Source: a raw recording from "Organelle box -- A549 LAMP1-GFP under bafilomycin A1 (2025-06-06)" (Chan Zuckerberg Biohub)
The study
Live A549 human lung adenocarcinoma cells, endogenously GFP-tagged at LAMP1 (a lysosome marker), were given bafilomycin A1 (5 or 50 nM), which blocks lysosomal acidification, or the vehicle DMSO, either 3 h or 20 h before the first frame. Each of the six conditions has nine fields in one well; fields of a well may overlap and are not independent replicates.

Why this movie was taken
It is one field of the 3 h vehicle control (uninfected, DMSO, well 04), for comparison with the drug-treated wells. Top left: LAMP1-GFP. Top right: brightfield, one plane. Bottom left: nuclear stain imaged in the DAPI channel. Bottom right: merge, GFP green and nuclear stain magenta. Spinning-disk confocal, 0.349 µm per pixel. There are only four frames, at 3, 4.65, 5.65 and 6.65 h after treatment, so cells can move, divide or detach unseen between them. GFP is a maximum projection that may not span the whole cell depth. Fluorescence is reduced in size and shown at fixed contrast with gamma 0.7; the brightest parts can saturate. No correction for bleaching, drift or focus was added. The recording was not chosen for what it shows.

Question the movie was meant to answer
In vehicle-treated cells, what are the amount, size and distribution of LAMP1-GFP signal and the state of the cells and nuclei, and does any of this change across the four frames?

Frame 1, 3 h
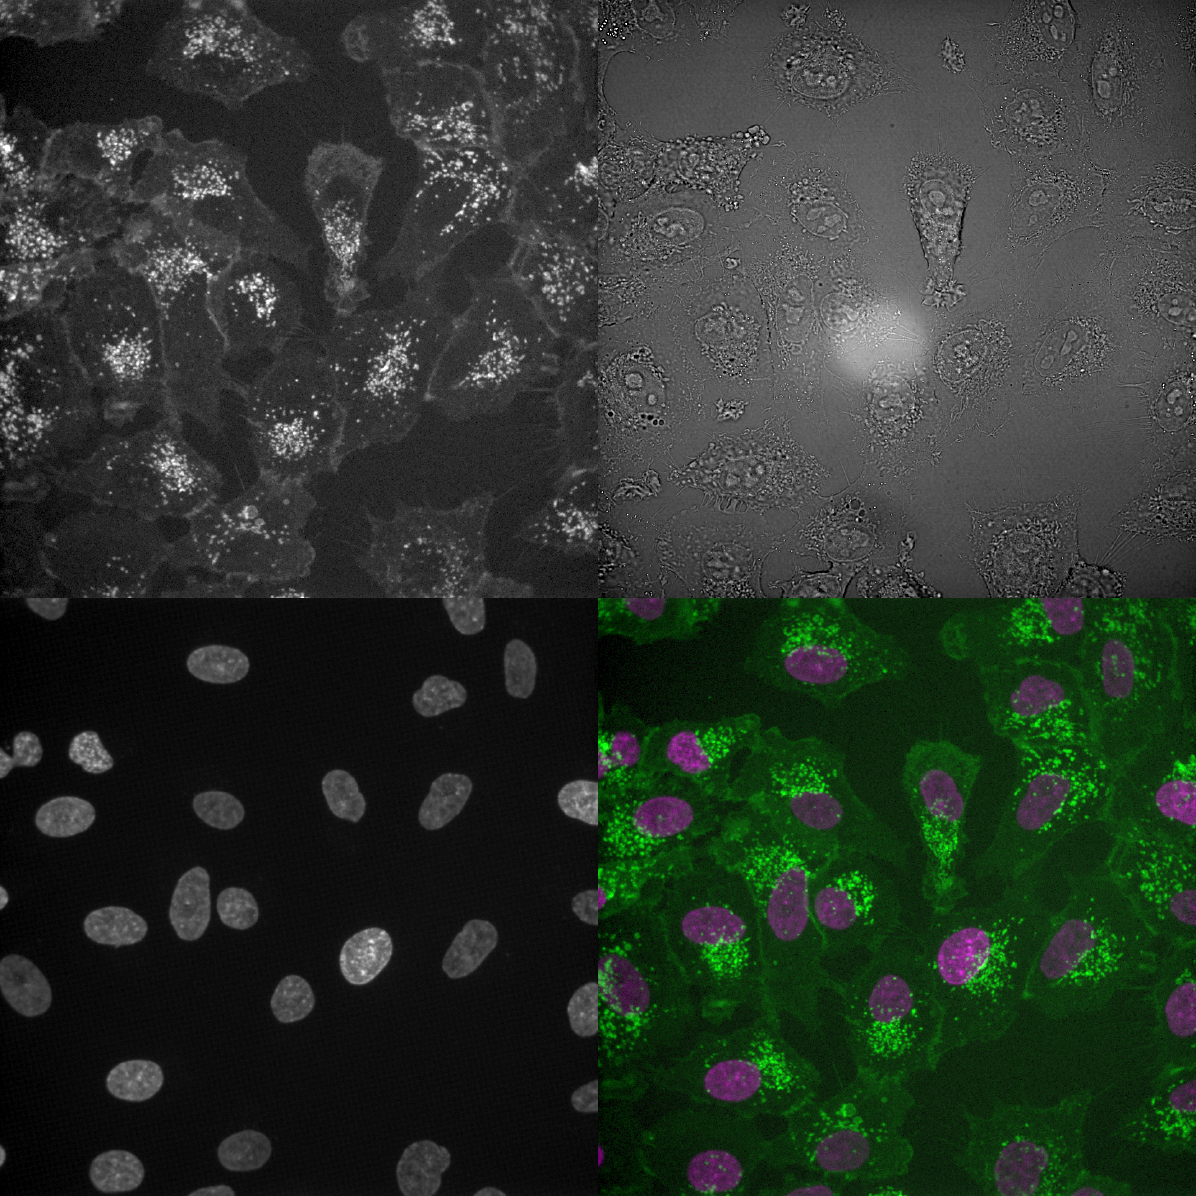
These A549 lung adenocarcinoma cells carry LAMP1-GFP at its native locus, so the signal follows endogenous production of a heavily glycosylated protein of the late endosome and lysosome membrane. In healthy cells, the V-ATPase pumps protons into these organelles to activate their hydrolases, while dynein and kinesins move them inward and outward along microtubules. Bafilomycin blocks that pump; this well received only DMSO, so it shows lysosome number, size and placement with the pump uninhibited. LAMP1 marks membrane, not pH, so acidity itself is not measured.

At 3 h, most cells hold many small LAMP1 puncta gathered on one side of the nucleus, probably around the microtubule-organizing centre, with a few scattered toward the periphery. Fainter LAMP1 outlines many cell borders, consistent with a small plasma-membrane pool delivered by secretion or lysosome fusion. Most cells are flat and spread; one wedge-shaped cell looks polarized for migration, with its lysosomes packed between nucleus and a narrow end that finishes in a ruffled swelling. Nuclei are mostly smooth interphase ovals. At the left, one small, irregular nucleus has coarse, clumped chromatin and takes up the most dye among the whole nuclei; early mitosis or stress are both possible. Beside it, two small nuclear lobes are joined by a narrow chromatin neck, either a deeply lobed nucleus or sisters left connected by an incomplete division. Enlarged LAMP1 structures are rare, though a few cells contain vacuoles in brightfield.

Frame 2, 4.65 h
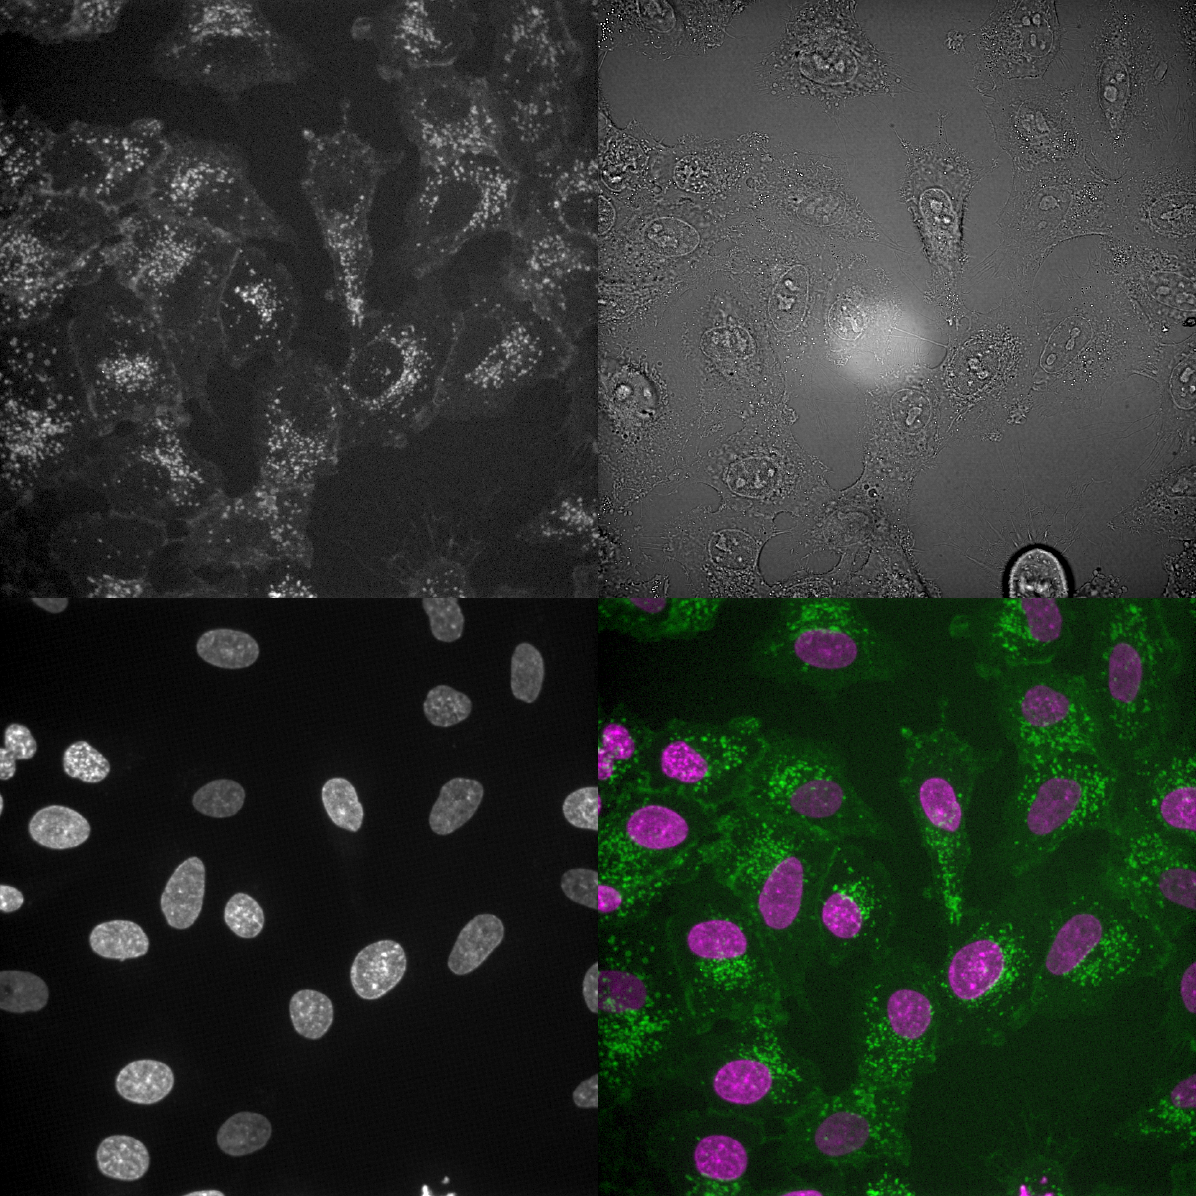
A cell near the lower edge has rounded up, most likely to enter mitosis. Spread flat at 3 h, it is now a smooth, refractile sphere anchored by fine LAMP1-bearing retraction fibres that reach back over its former footprint. In mitosis, actomyosin cortical tension and osmotic pressure drive this rounding. Its large, dim nucleus has been replaced by compact, very bright chromatin in separate bodies at the field edge. The smooth outline favours mitosis, but separate bodies could be misaligned chromosomes or apoptotic fragments, and most of the chromatin is cut off.

Elsewhere, LAMP1 puncta remain small and mostly on one side of the nucleus. Clusters are looser in about nine of fourteen cells measured, perhaps through microtubule-based transport, and puncta are about a quarter dimmer, which bleaching could explain. No widespread swelling appears. The wedge-shaped cell has stretched its narrow end by about 5 µm, with lysosomes lined along it, and has put out pointed processes from its broad end, where a few puncta now lie; its nucleus barely moved.

The clumped nucleus at the left remains intact after 1.65 h and its cell is flatter, so early mitosis now looks unlikely. The two-lobed nucleus beside it also persists. Nuclei stain about 1.5 times more strongly on average, probably from continuing dye uptake rather than added DNA.

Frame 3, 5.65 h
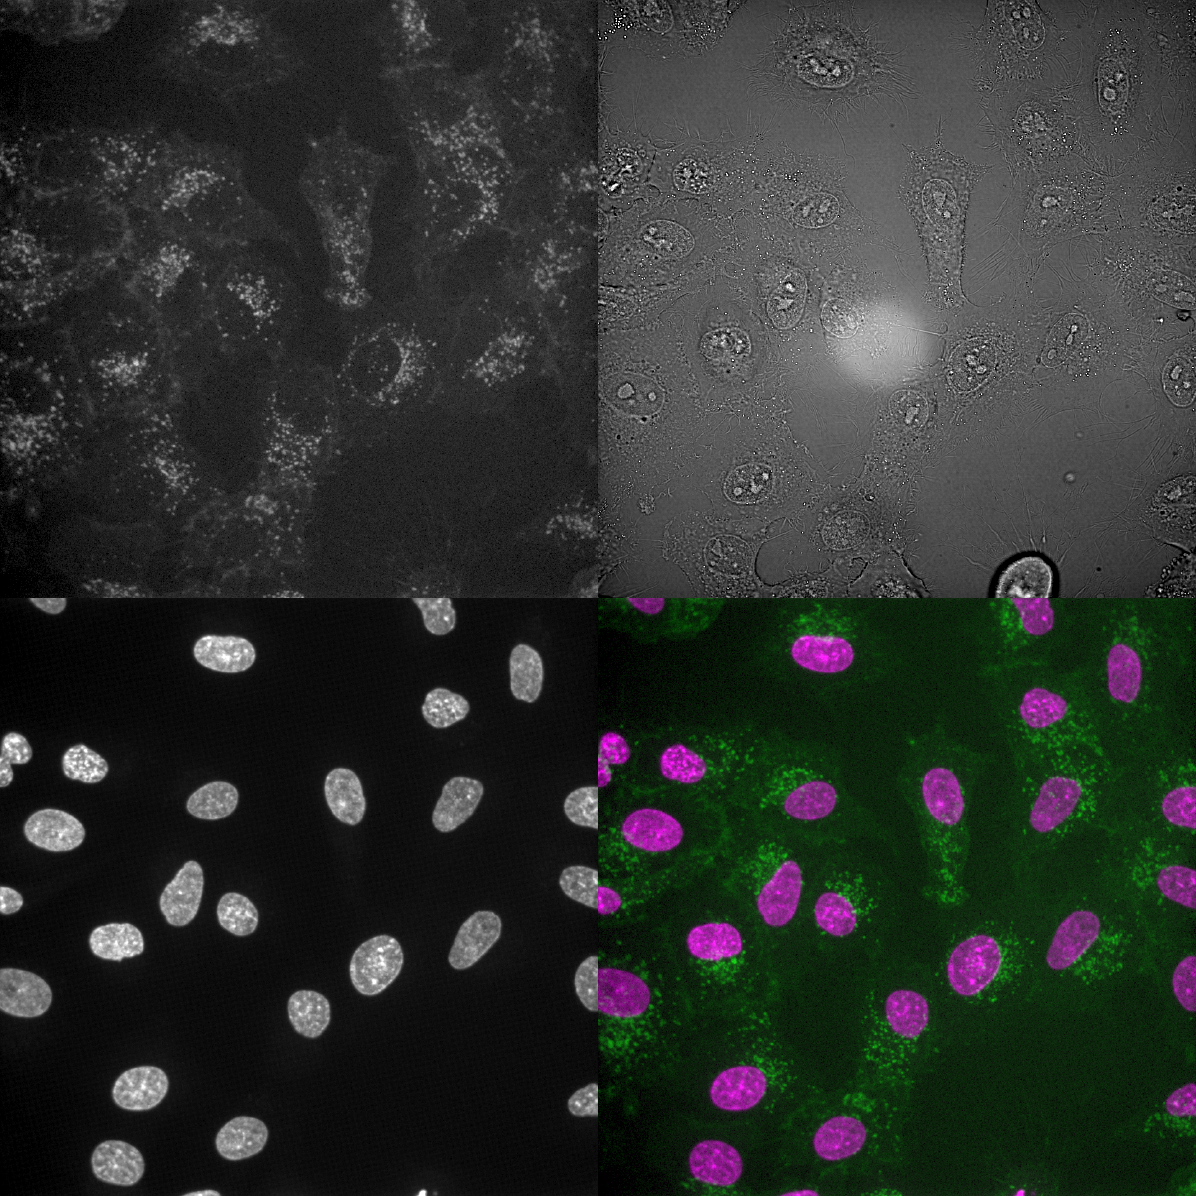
The wedge-shaped cell has pulled in its narrow end by about 7 µm, leaving it shorter and blunt, with lysosomes along it and in a small terminal knob. Actomyosin contraction with adhesion release probably drove this. The broad end has not clearly advanced, so this is shape change more than migration. Near the top, another cell has drawn in its margin, leaving radiating fibres, while its LAMP1 puncta stay massed on the same side of the nucleus as before.

LAMP1 clusters have tightened in twelve of fourteen cells measured and none swell, so the loosening at 4.65 h was not a lasting trend. Puncta and cell borders are dimmer across the field, puncta to about half their 3 h brightness. The fractional loss per frame is much the same over this 1 h interval as over the previous 1.65 h, and bafilomycin wells fade alike, so bleaching at each exposure is a likelier cause than LAMP1 turnover.

The cell at the lower edge stays round an hour later without visible division; one bright chromatin body and a faint second remain in view, so prolonged mitosis or death are both possible. The clumped nucleus at the left is unchanged, further weakening mitosis. Previously dim nuclei have caught up with the others, halving the spread in staining and supporting continuing dye uptake.

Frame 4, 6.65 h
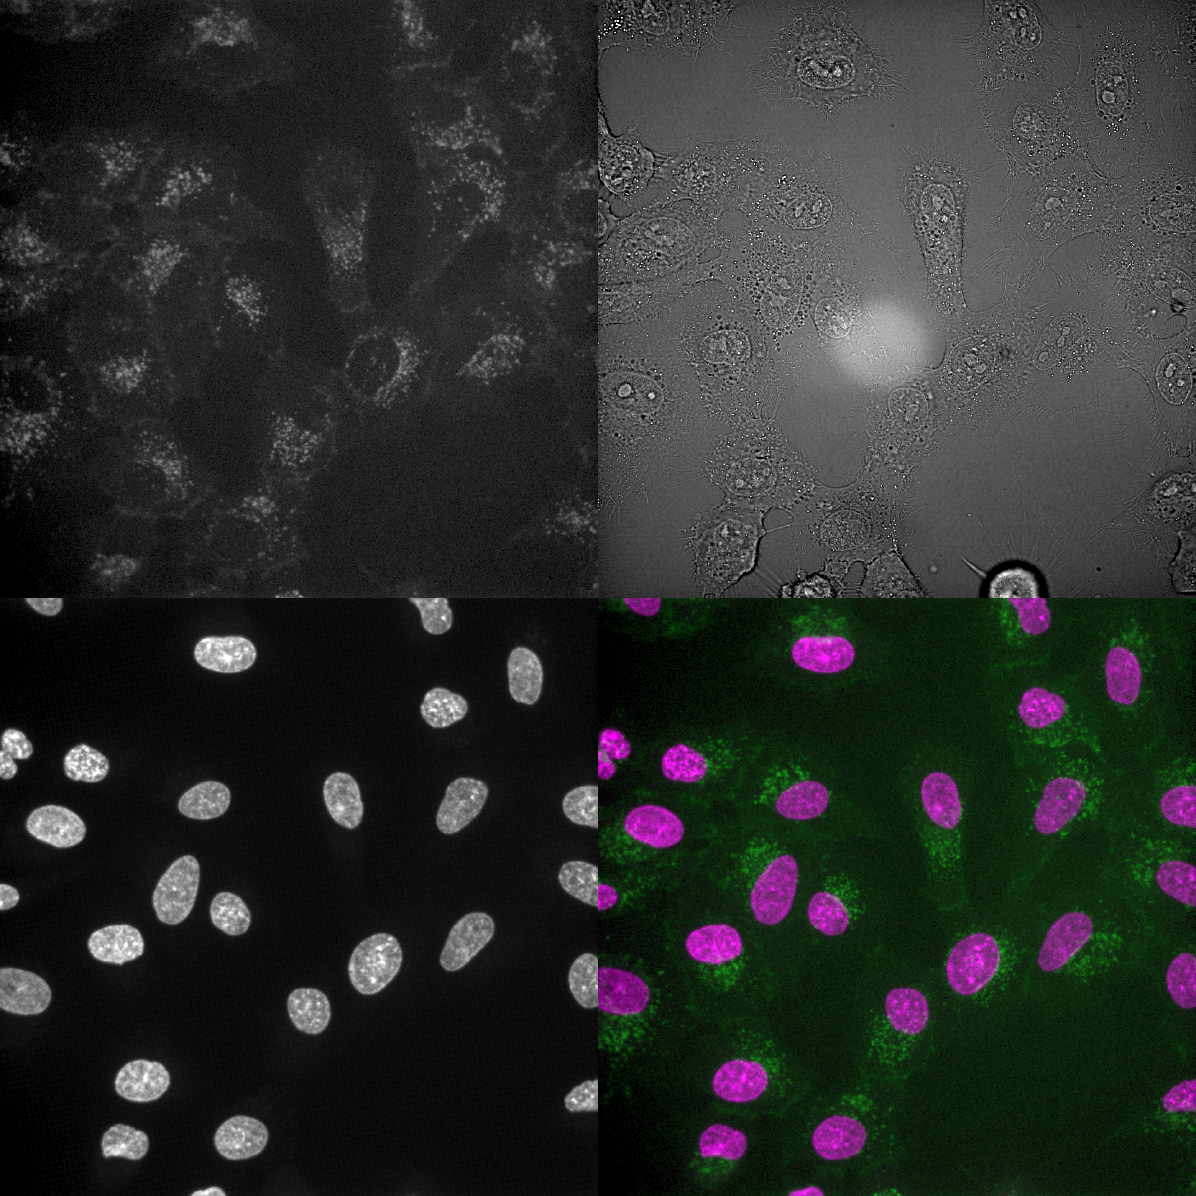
Some cells contracted over this hour, most clearly one near the lower left, where the cell has drawn into a thicker, sharply edged body with concave margins. Its nucleus, previously round and smooth, is indented and covers about a quarter less area (296 to 220 µm²). The compact LAMP1 cluster that lay below the nucleus at the field edge has been drawn into view, still beside it. Actomyosin contraction with loss of adhesion could let the nucleus relax from its flattened shape; early stress is also possible, but the chromatin has not fragmented. The cell with the two-lobed nucleus at the left edge has also contracted, leaving short retraction fibres.

The wedge-shaped cell has rounded its broad end, and the LAMP1 knob at its narrow tip is gone. The tip itself has not shortened further, so its puncta have moved back through the cell toward the nucleus, probably by dynein-driven transport. Across the field LAMP1 is dimmer, so sparse peripheral puncta may simply be undetected. Small vesicles stand out around several nuclei in brightfield, but LAMP1 shows no matching swollen rings, and focus may contribute. Nuclear staining has nearly levelled off.

The lower-edge cell has stayed round across 2 h of frames and its chromatin is now out of view; a normal mitosis looks less likely, and delay, arrest or death are possible.

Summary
In these A549 cells, lysosomes act as digestive compartments that the V-ATPase acidifies and that motors move along microtubules. LAMP1-GFP marks their membrane, not their pH. At 3 h most cells held many small puncta gathered beside the nucleus, with sparse peripheral ones and faint LAMP1 at cell borders. By 4.65 h several clusters were looser, and by 5.65 h most had tightened again, so lysosome placement fluctuated modestly around a perinuclear arrangement, probably through a changing balance of dynein and kinesin transport. Puncta kept the same small apparent size throughout, while their brightness fell by about 26–31% at each frame, to roughly 37% of the start.

Cell shape changed more than lysosome size. The wedge-shaped cell stretched its narrow end by 4.65 h and pulled it in by 5.65 h, probably by actomyosin contraction and adhesion release, while its nucleus barely moved; by 6.65 h lysosomes had left the tip without further shortening. A lower-edge cell was round from 4.65 h onward, and a lower-left cell contracted by 6.65 h as its nucleus became indented. Most nuclei remained smooth interphase ovals.

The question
The movie answers this partly. All four frames show small, mainly juxtanuclear LAMP1 puncta without lasting, widespread enlargement. The 3 h frame gives the best baseline for amount and peripheral distribution. The dimming cannot be read as LAMP1 loss: the loss per frame is similar whether the interval is 1.65 or 1 h, and other vehicle and bafilomycin fields fade alike, which fits bleaching and hides sparse puncta. Most cells remain spread with intact nuclei. The exceptions are the rounded cell (4.65–6.65 h), the contracted lower-left cell (6.65 h), a small clumped nucleus (all frames) and the two-lobed nucleus beside it (all frames), whose cell contracted at 6.65 h. Acidity and degradation were not measured. Puncta near the resolution limit could hide modest swelling, and any drug effect needs the matched bafilomycin wells; this is one field of one well.

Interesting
1. The lower-edge cell stayed round for at least 2 h without visible division, with its chromatin in separate bright bodies when last seen. In human cells mitosis is usually completed in less than an hour, and intense illumination prolongs it (PMC10620154), so this could be mitotic delay, perhaps from light, or death. In another field of this well a similar round cell flattened with its chromatin still in several bright lobes, consistent with a failed division. Confidence in the cause is low because most of the chromatin is out of view. Five-minute imaging with tubulin and caspase reporters, at lower light and with and without dye, would distinguish these.

2. Nuclei stained unevenly at 3 and 4.65 h; dim ones largely caught up by 5.65 h, and mean staining, by then doubled, nearly levelled off. Uptake kinetics is a likely cause. A549 cultures do vary in ABCG2-dependent Hoechst efflux (PMC5113006), but that it acts here, on a dye not named, is a guess. An ABCG2 inhibitor and DNA-content measurement after fixation would test this.

3. Small vesicles stood out around several nuclei at 6.65 h without matching LAMP1 rings. They could be lipid droplets, macropinosomes or lamellar bodies; confidence is low because focus varied and GFP was dim. BODIPY, fluid-phase dextran and ABCA3 labelling, with brightfield z-stacks, would separate them.

